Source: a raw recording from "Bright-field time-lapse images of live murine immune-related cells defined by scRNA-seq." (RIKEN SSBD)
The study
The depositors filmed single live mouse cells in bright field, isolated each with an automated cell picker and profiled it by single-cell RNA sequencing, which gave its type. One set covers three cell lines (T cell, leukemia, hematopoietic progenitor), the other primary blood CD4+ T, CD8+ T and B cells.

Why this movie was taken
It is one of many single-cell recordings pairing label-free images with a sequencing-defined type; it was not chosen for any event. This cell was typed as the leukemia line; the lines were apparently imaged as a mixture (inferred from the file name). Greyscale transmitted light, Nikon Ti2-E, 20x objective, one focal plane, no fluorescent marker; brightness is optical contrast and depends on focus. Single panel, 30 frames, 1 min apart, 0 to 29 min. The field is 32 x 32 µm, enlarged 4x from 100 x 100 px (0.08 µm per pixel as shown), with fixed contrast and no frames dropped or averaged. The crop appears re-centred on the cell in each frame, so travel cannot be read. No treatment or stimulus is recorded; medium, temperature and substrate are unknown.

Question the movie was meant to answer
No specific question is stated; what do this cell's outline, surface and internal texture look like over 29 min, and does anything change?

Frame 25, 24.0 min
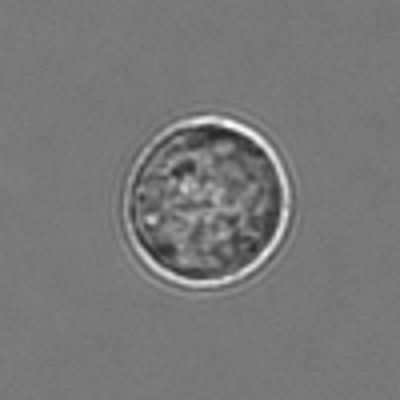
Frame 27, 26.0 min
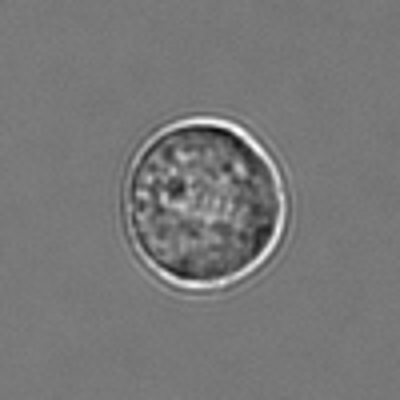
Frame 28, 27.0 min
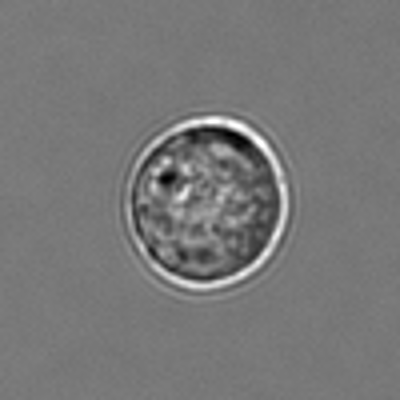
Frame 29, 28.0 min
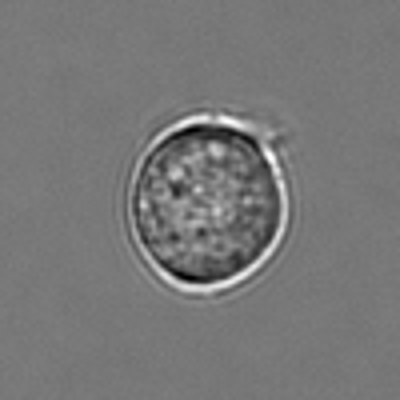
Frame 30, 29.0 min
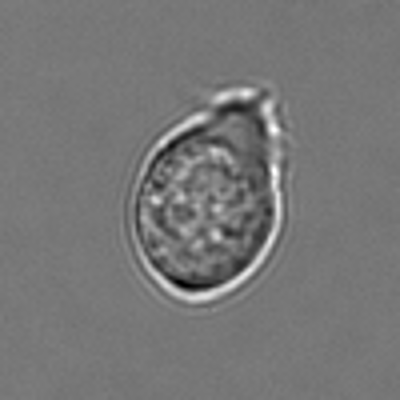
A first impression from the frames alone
A rounded leukemia cell breaks symmetry in the last minute, becoming a teardrop with a broad protrusion. Seen: for 28 min the cell never departs far from a sphere or mild oval. Between 28 and 29 min one shoulder advances about 3 µm on a base about 7 µm wide, and the cell becomes roughly 16.6 by 11.7 µm. The front is smooth inside, with a beaded, notched edge. Inference: the cell is probably polarising through an actin pseudopod, a bleb or a mixture. No stimulus is recorded, so the trigger is unknown. It could be spontaneous, could follow accumulated light, temperature or settling stress, or could come from handling near the end of recording.

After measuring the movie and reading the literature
Round leukemia cell pushes out one protrusion
A mouse leukemia cell that had stayed nearly round for 28 minutes pushed out one broad protrusion in the last frame of its film, an onset seen once, while two of three other leukemia cells in the same collection were protruding throughout and one never did.

What could not be tested comes first. The event fills one frame at the end of the film; there is no later image, marker, inhibitor or second movie from this plate. Its persistence, driver and trigger are unknown.

What is seen is one event in one of four leukemia cells. For 28 minutes the outline is nearly circular (aspect 1.02-1.17); at 29 minutes it is a teardrop of about 16.5 x 11 um by the bright rim. The tip rises 3.1 um in one interval, when no earlier one-minute step exceeded 0.83 um, and the body narrows by 1.1 um, when no earlier step exceeded 0.37 um. That abrupt narrowing shows one deforming cell and speaks against an overlapping neighbour. Estimated volume is constant, but the scatter is 2.1% and the lobe about 4%, so it adds little; projected area rises 8%. Enlargement, cropping and fixed contrast cannot create a lobe of about ten raw pixels, and no frames were averaged; the fine beading is near the resolution limit.

The onset is less sudden than described. A frilled corner is present at 28 min and the cell was mildly bipolar around 17-22 min, though its axis tends to vertical in earlier frames too.

Sister movies make protrusion ordinary without repeating this onset. Two of three other leukemia cells are protrusive in 30 of 30 frames and one in 0 of 30; the progenitor reaches the same tip height in 14 and the T cell in 6. Some of this is attached narrow material: trimming it leaves aspect at or above 1.4 in 29 and 15 of 30 frames in the two active leukemia cells. The lobes, pleated sheets and spikes are plain by eye. The quiet-to-active switch appears in 0 of 5, so that this cell joined the state of its sisters is inference.

In none of the five other movies is the last interval the largest change, which argues against a common disturbance before picking. A plate-13 disturbance remains possible.

A notched, fringed front favours an actin pseudopod or ruffle; clear contents also suit a bleb. One frame a minute cannot decide, since neutrophil pseudopods extend for about 5 s.

The record is silent and no source paper was found. The nearest paper opened, PMC7010256, reports 10-38% of human CLL cells polarising spontaneously in culture. Only this single mouse-line onset is left as new, without a new mechanism: a real but truncated example of known behaviour.

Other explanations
1. Pressure-driven bleb or a mixture (about 40%, within the ordinary reading). For: clear contents, inner arc between lobe and granular body. Against: angular, notched, fringed front; pleated lobes in 2 of 3 other leukemia cells. Not separable at 1-min sampling.
2. Disturbance or stress specific to plate 13 near the end (about 10%). For: last frame, largest frame difference of the movie. Against: in 0 of 5 other movies is the last interval the largest, but none of these is from plate 13, so this test cannot exclude it. Accumulated light or temperature stress was not tested.
3. Overlap by a neighbour or debris (about 4%). For: neighbours enter another crop; volume test is weak; area rises 8%. Against: continuous outline, abrupt narrowing three times the largest earlier step, nothing at the crop edge the minute before.
4. Rounded for mitosis, then respreading (about 5%). For: round cell with mild bipolar phase. Against: no furrow or daughters and no resolved chromosomes, but there is no DNA marker.
5. Focus, contrast, cropping or splicing artefact (about 1%). Against: checks.

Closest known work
Nearest: PMC7010256 (opened, passages): 10-38% of primary human CLL cells spontaneously adopt polarised shapes in culture, scored in unlabelled time-lapse (110-s frames). Same: round and protrusive leukemia cells coexist unstimulated. Differs: human CLL, fractions rather than one filmed onset. What is left as new: only this single mouse-line onset, which carries no new mechanism.
PMC9763939 (opened, passages): human CLL lines spontaneously motile, MCL lines rarely polarised but highly protrusive; under agarose.
PMC4749172 (opened, passages): Walker carcinosarcoma sublines, spontaneously blebbing or lamellipodial; rat, not leukemia.
PMC7725310 (opened, passages): pseudopod starts are stochastic; neutrophil pseudopods about 3.3 um in about 5 s. Same: lobe size. Differs: timing not resolved here, and 28 quiet minutes is far longer than the pauses described there.
PMC4328143 (opened, one passage; abstract): contractility fluctuations trigger a stochastic switch to stable-bleb polarity in zebrafish progenitors; no myosin evidence here.
PMC5614560 and PMC13160139 (not opened, abstracts): lamellar actin pseudopods in HL-60; Ezrin-positive pseudopods in AML cells.

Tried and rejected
Overlap: rejected on narrowing; constant volume was my first argument and proved too weak to carry it. Recording fault: none found. Dataset-wide end effect: not seen in 5 of 5 other movies, though the progenitor's last interval is among its larger ones. Attached blobs as the cause of high aspect in the other leukemia cells: trimming leaves plate1_62 at 29 of 30 but cuts plate15_18 from 26 to 15. Fringe SD outside the rim (3.7-4.1 at 28 min against about 3) was raised all round and not only at the corner, so it is not evidence. High-gain view saturated and gave nothing. Travel not measurable because crops are re-centred. Display: 4x bicubic enlargement smooths detail below about 0.3 um, so beading and notches are near the limit; no frames were averaged or dropped, and the 3-um lobe is about 10 raw pixels.

